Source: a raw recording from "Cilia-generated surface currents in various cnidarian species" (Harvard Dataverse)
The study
The authors filmed live cnidarians of many groups (corals, anemones, corallimorpharians, zoanthids, octocorals, hydrozoans, scyphozoans, cubozoans and a staurozoan) with fluorescent beads to trace any water movement along the body surface and examine whether cilia play a part. There are usually three specimens or colonies per species; no treatments or controls are recorded.

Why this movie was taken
It is one recording of that survey. C. californica is a corallimorpharian, a skeleton-free polyp with knob-tipped tentacles around an oral disc. A concentrated suspension of 63-75 µm beads was applied at an unrecorded time. Single magnified colour view under red fluorescence lighting; beads are bright dots, clumps or clouds, or discs when out of focus. No tissue stain is recorded and cilia are not labelled. Orientation is unknown; the round black border is the edge of the optics. About 16 µm/pixel (inferred). 300 frames, 0.1668 s apart, cover 0.0-49.9 s of a 94 s video, one frame in five kept, assuming real-time playback. Beads can also move by sinking, leftover flow or animal movement, and can stick in mucus; the camera or operator can shift the view, focus or brightness.

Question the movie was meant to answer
Do beads move relative to the animal's surface, and if so where, in which direction and how fast?

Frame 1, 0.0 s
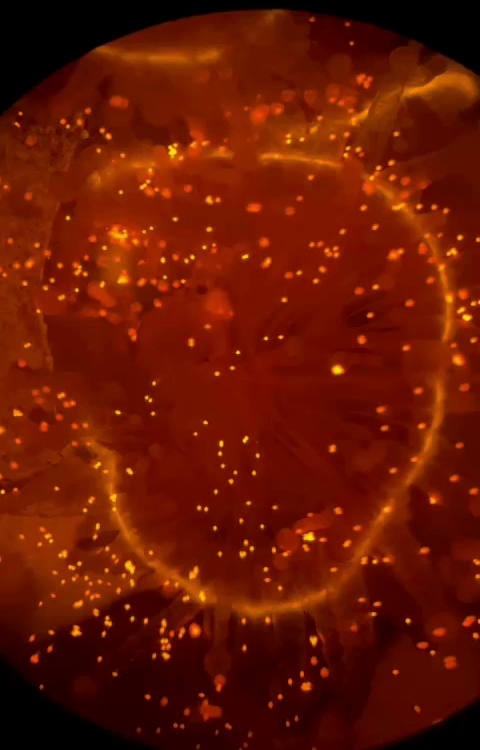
The subject is a *Corynactis californica* polyp, a soft sac of two cell layers around mesoglea, apparently expanded with its oral disc facing us. The glowing ring, several millimetres across if the inferred scale holds, is probably the disc margin. No tissue stain is recorded, so its glow may be natural fluorescence or scattered light. Narrow stalks extend outward from it, at least one ending in a swelling, as expected of knob-tipped tentacles. Faint lines converge inside the disc, probably where mesenteries, the partitions of the gut cavity, attach beneath; the mouth is presumably near their meeting point, though no opening is clear. Similar bright edges beyond the ring suggest neighbouring polyps.

In other anthozoans, ciliated ectoderm drives water and mucus across the surface, carrying food or clearing sediment, while muscles bend tentacles and reshape the disc. The beads will test whether this polyp generates such transport. Cilia themselves are unlabelled.

At this moment the polyp looks open rather than contracted. Beads lie scattered over its disc, margin and surroundings, mostly singly with a few clumps, which mucus could be binding. Sharp and blurred beads occupy different depths, so some probably float above the tissue. A single frame cannot yet show flow or its cause.

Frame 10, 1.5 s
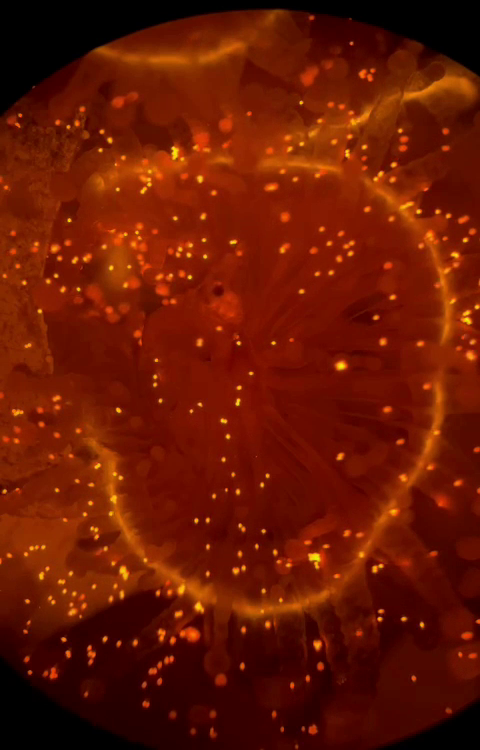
Water over the polyp is already moving beads two ways while the disc margin stays nearly in place and open. Most beads over the outer disc go outward: a clump near the margin moves toward it at about 0.23 mm/s, and a loose group across the disc fans out in a different radial direction at roughly 0.15-0.4 mm/s (speeds use the inferred scale). Beyond the rim, sharp beads on one side stream away from the polyp at 0.15-0.45 mm/s. Nearer the centre on the opposite half, several beads instead head inward at about 0.2-0.4 mm/s. These diverging directions rule out a simple camera shift.

Beating cilia could drive this; in corals they transport particles toward or away from the mouth (PMC7200650). Bulk water motion, such as the applied suspension spreading after it met the disc, is equally possible, especially for beads above or beyond the tissue. Slower beads may lie in the surface layer or be held by mucus.

A dark spot and pale lump near the centre also drift sideways, so tentacle or other tissue is probably moving there. No muscular contraction of the disc is evident.

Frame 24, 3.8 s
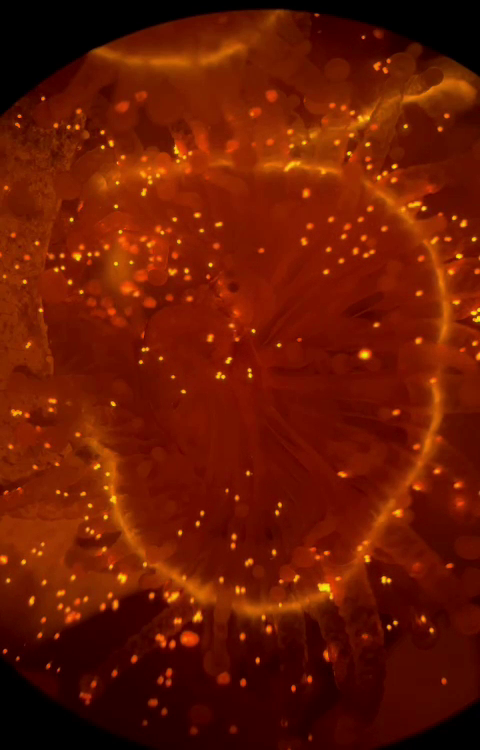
Water over the disc is sorting beads in two opposite directions. On one half of the disc, beads inside about half the radius move toward the centre at roughly 0.2-0.4 mm/s, briefly reaching 0.5, while those farther out fan toward the margin at about 0.15-0.3 mm/s, leaving a widening bead-free gap. The clump followed earlier has reached the margin at nearly its earlier speed, and beads across the disc still move outward.

Neither a camera shift nor uniform drift explains this divergence over a disc that stays open. Ciliary tracks could run both ways: in black corals, ciliary flow moves up to the mouth and then spreads toward the tentacles (PMC13319206). Leftover flow from the suspension, splitting over the disc, remains an alternative. No bead visibly enters a mouth, so the inward stream could instead cross the centre.

The central dark spot moved sideways about 0.3 mm and the adjoining lump changed shape, possibly a moving tentacle or mouth lip.

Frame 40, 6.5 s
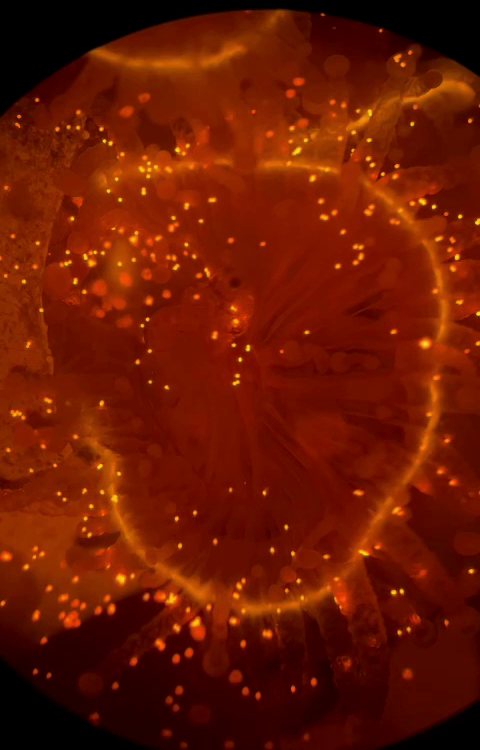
Water keeps moving beads two ways over the disc, and the inward stream, now slower, has begun to cross the centre. Beads converge into a narrow column along the edge of a rounded central dome, probably the raised oral cone, at roughly 0.1-0.2 mm/s, down from 0.2-0.5. Most are still on the near side, but a leading bead passes the pale lump and continues toward the opposite margin at about 0.2-0.25 mm/s. A through-stream therefore fits better than a trap at the mouth, although mucus or the lump may delay some beads. None is seen being swallowed.

Elsewhere outward transport continues. A bright clump travels to the margin at about 0.37 mm/s, and another slips past the margin beside a tentacle base and dims. On one sector of the outer disc, a bead stays almost fixed while close neighbours go outward at about 0.15-0.3 mm/s. Such differences probably reflect height above the tissue or sticking in mucus. Ciliary drive and residual flow remain unresolved, with no disc contraction evident.

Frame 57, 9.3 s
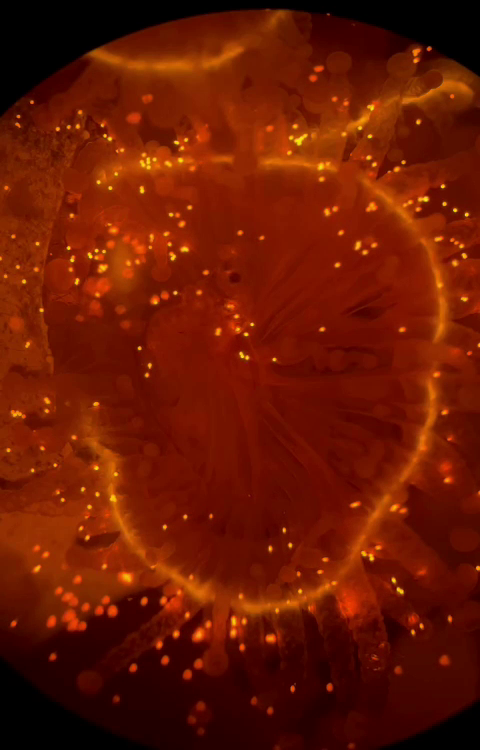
The polyp keeps its disc open while water carries beads along the edge of the central dome and out across the far side. The column beside the pale lump shortens: a pair at its far end moves toward the lump at about 0.15 mm/s and others close in. The bead that led them has already left the lump behind and travels toward the opposite margin at about 0.25 mm/s. This supports one stream crossing the centre, with beads queuing where mucus or a tissue fold slows them. Ciliary tracks or residual flow could both drive it. No bead is seen being swallowed.

Toward the margin, two beads that started on diverging paths travel outward at roughly 0.24 mm/s each. The near-fixed bead noted earlier still holds its place, so it is probably stuck to mucus or tissue, and it indicates that the disc is not sliding far beneath them. The bright clump crossed the margin within about a second at roughly 0.5 mm/s. Outward flow that persists at similar speeds is compatible with ciliary pumping, but does not prove it.

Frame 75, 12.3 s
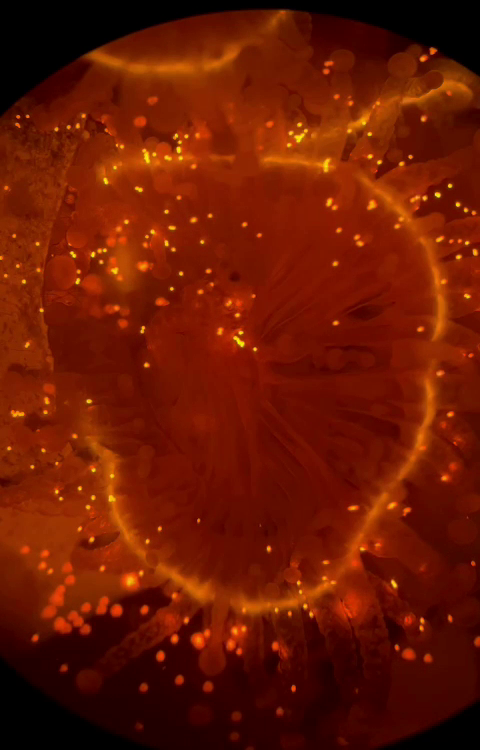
Water draws the column along the central dome into a compact clump, yet the centre does not retain everything. The far pair closed in at about 0.15 mm/s and another bead joins from the side at about 0.12 mm/s, so several beads now lie together against the pale lump, probably slowed by mucus or a fold. At least two others slide past the clump and continue toward the opposite margin at about 0.15-0.25 mm/s. The clump is thus a leaky hold-up in a crossing stream; neither cilia nor swallowing can be seen.

At the outer disc, the near-fixed bead still holds while a neighbour moves outward at about 0.3 mm/s and catches a slower one. Both then dim at a tentacle knob, whose glow increases, probably because they pass beneath its translucent tissue. Beads crossing the nearby margin creep at only about 0.1 mm/s, perhaps in slower water close to the tissue.

A large blurred patch sweeps outward over tentacles at roughly 1 mm/s. If it is loose material rather than a tentacle, overlying water still moves independently, so residual flow remains a rival to cilia.

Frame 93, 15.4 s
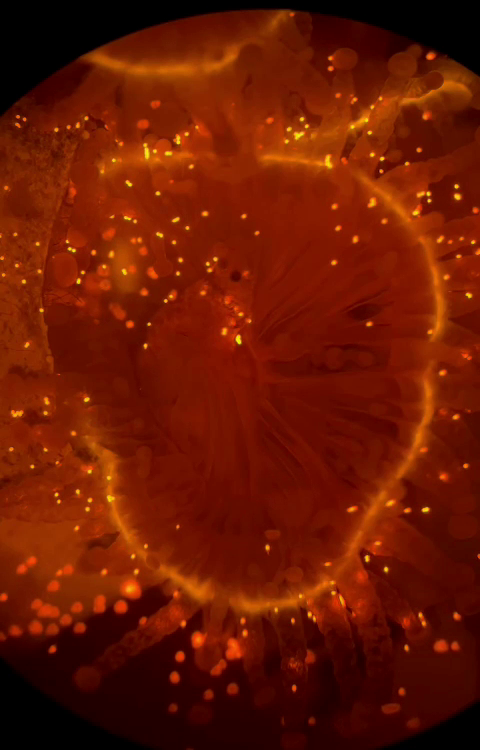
The outer disc still sends material outward, but in one sector water probably well above it moves much faster than beads near the tissue. A blurred particle appears over the disc partway through and heads toward the margin at about 0.7-0.8 mm/s; a second, already among the tentacles, moves outward at about 0.6 mm/s. Below, a sharp bead travels marginward at only about 0.15 mm/s and the near-fixed one holds.

In black corals, ciliary flow runs fastest close to the ciliated surface (PMC13319206), so this gradient favours overlying flow here, though mucus drag could mask ciliary drive. Transport is uneven: on another flank one bead moves outward at about 0.2 mm/s while others nearer the margin hardly move, and on the bead-rich flank some still reach the rim at up to 0.28 mm/s.

At the edge of the central dome the clump stays, probably held by mucus, but the side bead slips past it and heads for the bead-rich flank. A short slit on the dome, about 0.9 mm from the clump, may be the mouth. No swallowing is visible. On one flank the margin has drawn in about 0.2 mm, a slow contraction or tilt of the disc.

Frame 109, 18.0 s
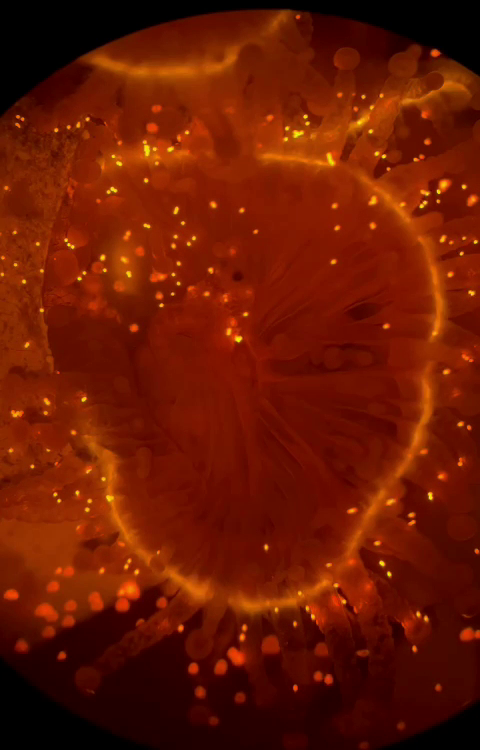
Water above the polyp keeps crossing its margin while the layer beneath that path stays slow. A translucent flake, tumbling as it goes and probably the particle seen earlier over the disc, travels over the rim and out among the tentacles at about 0.9-1.0 mm/s, somewhat faster than over the disc. Such fast, nearly straight travel far from the tissue favours overlying current over local ciliary beating. Beneath its path, the near-fixed bead barely moves, and beads among the tentacles drift at only about 0.1 mm/s, some sideways along the rim.

Transport near the surface remains uneven. On one flank a bead goes outward at about 0.11 mm/s, slower than before, while several others stay put. On the bead-rich flank, scattered beads shift marginward at roughly 0.1 mm/s, the faster ones near 0.2, and beads leaving the central dome join them at about 0.15-0.17 mm/s. Weak ciliary clearing or slowed near-surface flow could explain this.

The clump at the dome's edge stays in place, probably bound by mucus, with no visible swallowing. The disc remains open.

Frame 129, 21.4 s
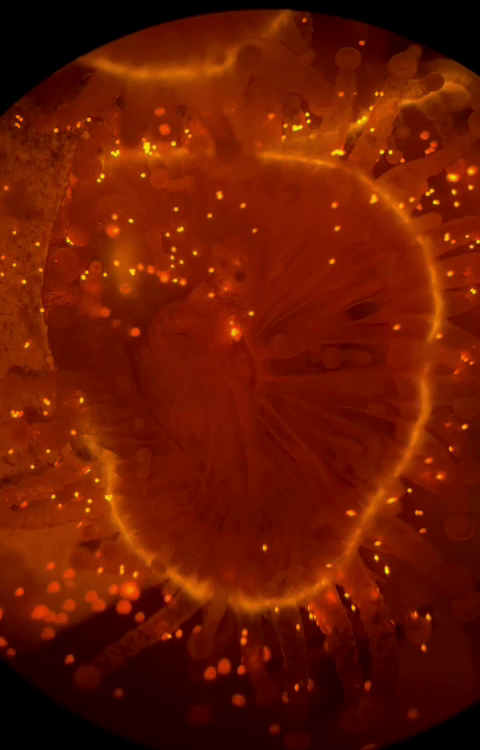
Near-surface transport now depends on where a bead lies over the polyp. On the flank facing away from most beads it is almost spent: one bead still creeps toward the margin at about 0.06 mm/s and several others hold position. On the bead-rich flank, beads leaving the central dome continue marginward at about 0.1-0.2 mm/s, nearly as fast as before. A general decay of leftover flow would slow both flanks, so this difference suggests local drive, possibly ciliary, or beads riding higher on one side; mucus may be trapping the stationary ones.

Between tentacles beyond the margin, two beads close together, overlap and separate within three seconds, one probably slipping back toward the disc at about 0.1 mm/s. Another pair turns and parts nearby. Small eddies shed around tentacles, or opposing ciliary currents along them, could do this. Above, the flake leaves at close to 1 mm/s.

The clump at the dome's edge looks more compact, perhaps drawn together by mucus or a fold, though a focus change is possible. Swallowing is not visible.

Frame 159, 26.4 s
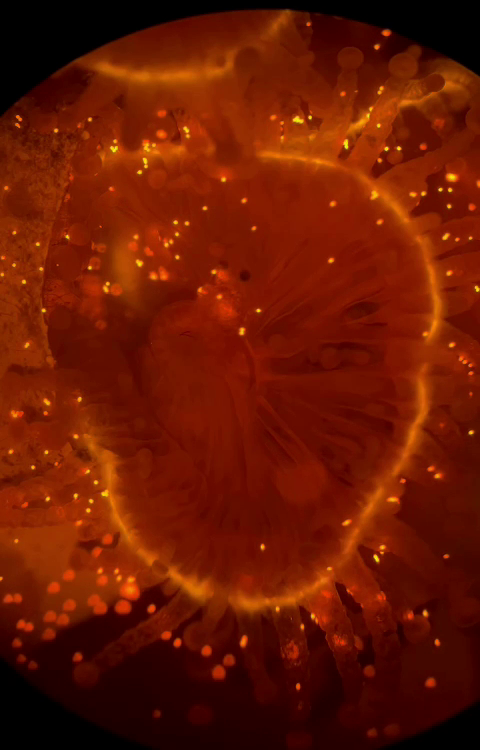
The clump at the edge of the polyp's central dome is moving again. At about 22-25 s its glow shifts roughly 0.35-0.4 mm into the pale lump and turns diffuse, while one bead stays behind. The shift runs along the dome toward the bead-rich flank, the way other beads have crossed, and not toward the short slit that may be the mouth. The beads have probably passed beneath translucent tissue or mucus; a folding lip or swallowing is less supported.

Tentacles show how such masking works: a blurred bead drifts sideways at about 0.1 mm/s until it overlaps a tentacle, whose tissue then glows with speckles. The bead probably lies behind it, its light scattering through the translucent wall, so such brightening need not mean capture.

Over the disc, a strongly defocused particle crosses marginward at about 0.7 mm/s, while the near-fixed bead holds and another near the rim creeps at 0.04 mm/s. On the bead-rich flank, though, one bead travels from the centre to the rim at 0.17-0.28 mm/s. Near-surface transport thus persists there while it has nearly ceased in the other sector. The margin on one flank keeps drawing in slowly, about 0.25 mm since the start.

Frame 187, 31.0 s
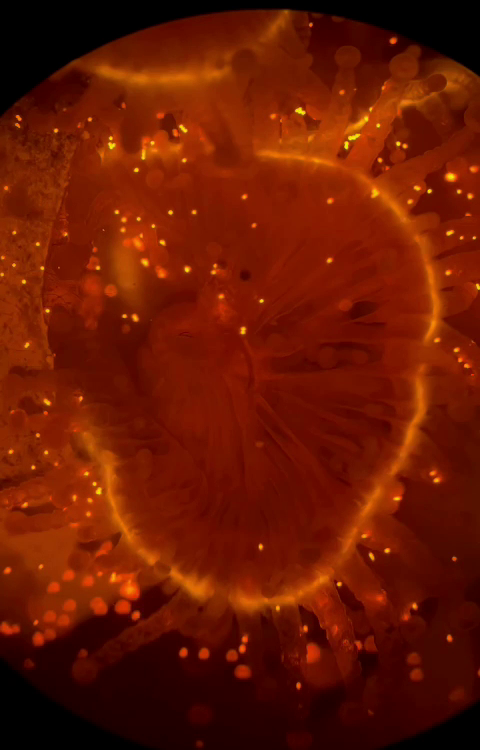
Behind one tentacle, water slowly carries a bead sideways, and the tissue glow proves temporary. The blurred bead that overlapped this tentacle re-emerges on its other side at about 0.1 mm/s while the speckles fade, so scattering through the translucent wall, not capture, explains the brightening.

At the rim, two beads creep from the outer disc across the margin at only 0.07-0.1 mm/s as the near-fixed bead holds. Weak cilia or drag-slowed leftover flow could move them. Higher up, one defocused particle finishes its run and smaller ones cross the disc outward at about 0.55-0.6 mm/s, supporting an overlying current.

The bead-rich flank remains the most active. One bead completes a journey from the centre toward that rim at 0.15-0.2 mm/s, and one group shifts toward the margin, while a neighbouring pair travels inward along the disc at about 0.15 mm/s. A small eddy or opposing ciliary tracks could produce this. At the edge of the central dome the diffuse glow dims slightly while a few sharp beads remain; masking, dispersal or defocus could explain that, and no bead is seen entering the slit.

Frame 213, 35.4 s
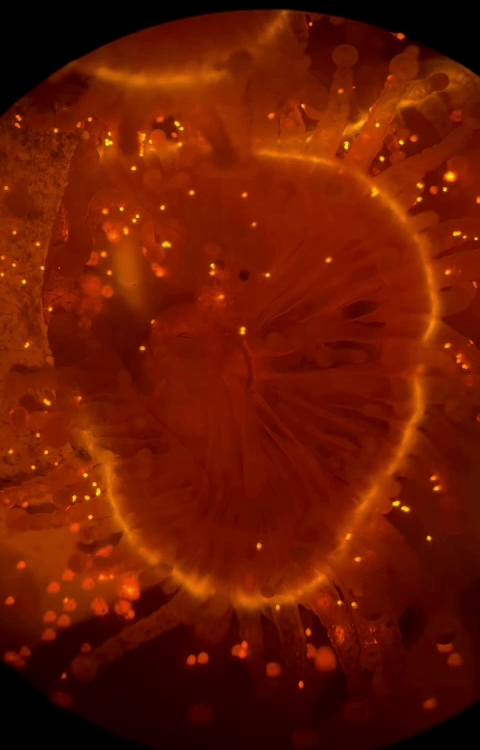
The polyp now moves its own tissue quickly: beyond the margin, a tentacle that had held its pose jerks sideways against its neighbour at about 34 s, closing much of the gap within roughly half a second. At about 34.7 s the broad tentacle beside it bends just as fast and closes a second gap. The nearby rim and near-fixed bead hold still, so this is not a camera shift. One-sided contraction of muscle-bearing epithelial cells is the likely cause, since ciliary currents or drift would not bend a tentacle so abruptly; the trigger, perhaps bead contact, is unknown. Beads near the tentacle bases shift up to about 0.3 mm sideways with the bend, so that transport is probably tentacle-driven rather than ciliary.

Overlying water still carries defocused particles marginward and outward at about 0.5-0.6 mm/s. On the bead-rich flank, beads continue toward the margin at about 0.07-0.12 mm/s, slower than before, and the inward-moving pair separates, at roughly 0.06 and 0.14 mm/s. A bead near the central dome moves away at 0.1 mm/s, while others stay, so retention there is incomplete.

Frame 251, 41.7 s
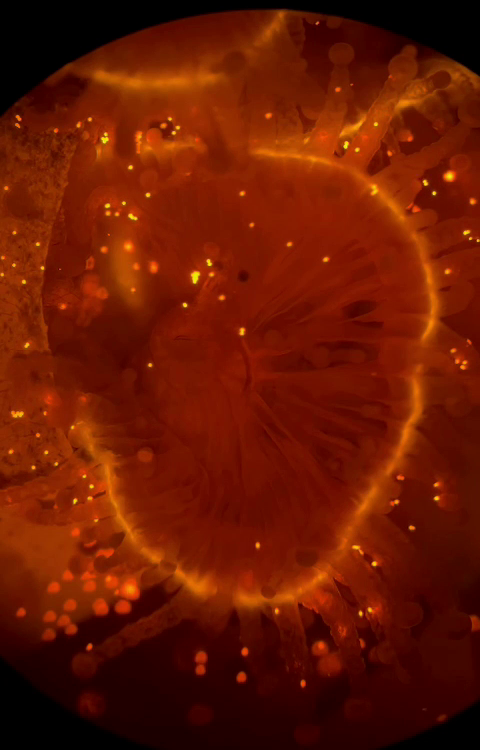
The polyp does not appear to have swallowed its catch. At the edge of the central dome, the diffuse glow creeps toward the bead-rich flank, and between about 37.5 and 38.9 s a sharp, bright bead clump appears at its leading edge. The clump then moves on in the same direction at roughly 0.06 mm/s. It is probably the earlier clump, carried beneath translucent tissue or mucus and uncovered on the far side, although newly arrived beads could contribute. A single bead continues away from the dome at about 0.1 mm/s while another comes in along its side at similar speed.

Beyond the margin, the swinging tentacle and its broad neighbour keep readjusting, and a cleft opens between tissue near their bases. Nearby, two bright beads reverse toward the rim, one at up to 0.3 mm/s around 39 s, then dim among short knobs. Tentacle bending could drag water inward; local cilia are an alternative, and capture is not shown. Beads crossing the rim still creep outward at only 0.04-0.05 mm/s as the near-fixed bead holds, so near-surface clearing here remains weak.

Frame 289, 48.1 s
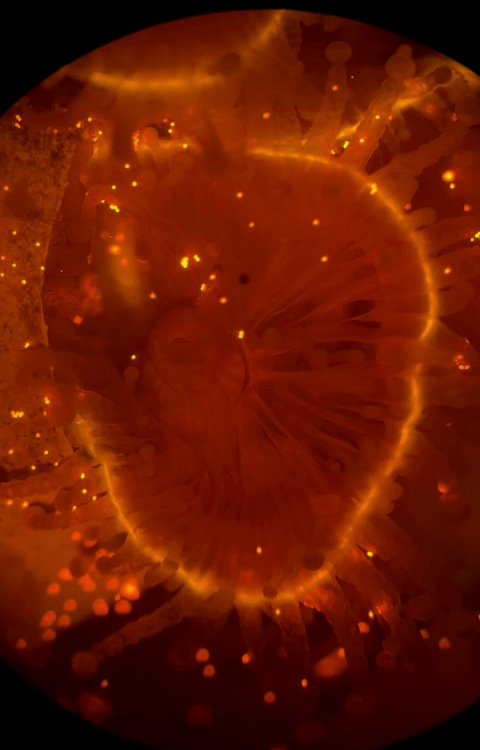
Outward transport over the polyp's disc persists, so fading leftover flow may not explain everything. The clump keeps moving away from the central dome toward the bead-rich flank at about 0.05 mm/s, leaving a few beads behind. Other beads on that flank travel outward at roughly 0.05-0.1 mm/s. Across the disc, another heads marginward along a different radius at about 0.1 mm/s, while its neighbours barely move. Ciliary clearing with patchy mucus adhesion could do this, as could a bead riding in faster overlying water; cilia remain unseen.

Beyond the margin, the tentacles have largely settled and the cleft remains. Several bright beads there dim or vanish, and a tentacle tip glows more as a blurred bead overlaps it, probably through masking and scattering by translucent tissue. Capture or sinking could contribute to the dimming. At the rim, one bead still creeps outward at 0.04 mm/s while the near-fixed bead holds, with no swallowing visible. One flank of the margin now lies almost 0.4 mm farther in than at the start, which a slow contraction or tilt of the disc would explain.

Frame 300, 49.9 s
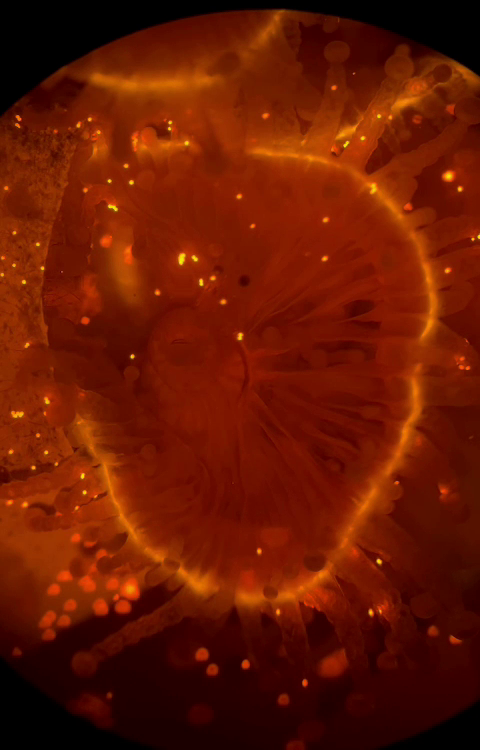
Water above the polyp still moves independently of the layer against its tissue. A strongly defocused particle crosses the outer disc at about 0.5 mm/s, more sideways than along a radius, which fits a current passing over the animal better than cilia pumping from mouth to margin. The near-fixed bead holds beneath this flow.

Closer to the surface, transport remains slow and patchy. The clump keeps leaving the central dome at about 0.05 mm/s, followed by a smaller bead, while another bead nearby stays put. A bead across the disc still moves marginward at about 0.1 mm/s as its neighbours hold, so local mucus adhesion or differences in height are likelier than a uniform ciliary current.

Beyond the rim, a bead travels outward along a cleft at about 0.1 mm/s, and another shrinks to a sliver at a tentacle's edge and vanishes, supporting masking over capture. Weak ciliary clearing remains possible but unproven; swallowing is not visible.

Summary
A *Corynactis* polyp held its oral disc open for 50 s while water moved beads over it in layers and in different directions. From the start, beads over the outer disc went outward (0.15-0.4 mm/s), while others on one half went inward (0.2-0.5 mm/s). The inward stream then crossed the centre along the edge of a dome, probably the oral cone, and continued to the opposite margin: single beads were followed across at 0.1-0.28 mm/s until about 32 s. Some beads clumped at the dome's edge by 12 s, glowed diffusely from about 23 s, probably beneath translucent tissue or mucus, and a clump emerged farther along the same path at 38 s. Swallowing was not seen. On the other flanks transport fell to about 0.1 mm/s or less by 18-21 s; on the bead-rich flank 0.1-0.2 mm/s persisted to about 30 s. Defocused particles, probably higher, crossed at 0.5-1.0 mm/s. At about 34 and 35 s two tentacles bent abruptly and moved beads. One flank of the margin slowly drew in by nearly 0.4 mm. Leftover flow explains part of this; local ciliary drive and mucus probably contribute, but cilia were never seen.

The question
Partly answered. Beads do move relative to the polyp: neighbours pass a nearly fixed bead on the outer disc, and the background substrate hardly shifts. Most go toward and across the margin, at 0.1-0.4 mm/s early and mostly 0.04-0.15 mm/s later, with faster travel on the bead-rich flank. Beads on one half first move inward, then across the centre and out; some move sideways or back among tentacles. Sharp beads over the disc fell from about 106 to 41 by 18 s and 21 by the end. The speeds are of the order of cilia-driven flows in black corals (a few tenths of a mm/s, PMC13319206), but that does not show the cause: application time is unknown, no bead-only or cilia-stopped control is recorded, height is unmeasured, and speeds depend on the inferred scale.

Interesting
1. Beads gathered centrally, yet no feeding was seen. The clump lay about 0.9 mm from a short slit on the dome, probably the mouth; the longer curved line where the radial lines converge is probably only the dome's edge. The clump then followed the crossing stream outward, so inedible beads may have been passed by rather than rejected. Specimens #1 and #3 also hold beads at the centre. Moderate confidence in the path, lower in the mouth. Offer food-coated and plain beads while filming the slit from the side.

2. A neighbouring polyp's rim advanced about 0.4 mm toward this one over 50 s, while one flank of this polyp's margin drew in by a similar distance and the substrate stayed still. Both polyps may be changing posture after disturbance. Moderate confidence; tentacles becoming clearer early is partly a focus change in the first 1.5 s. Film before and after adding beadless seawater at fixed focus.

3. Outside the rim, bead images grow to about three times their area between 0.0 and 18.0 s, while the rim stays sharp. They probably sink past the raised disc, so gravity could complete clearing. Moderate confidence; tentacle currents are an alternative. Compare neutrally buoyant and heavy beads, with depth tracking.

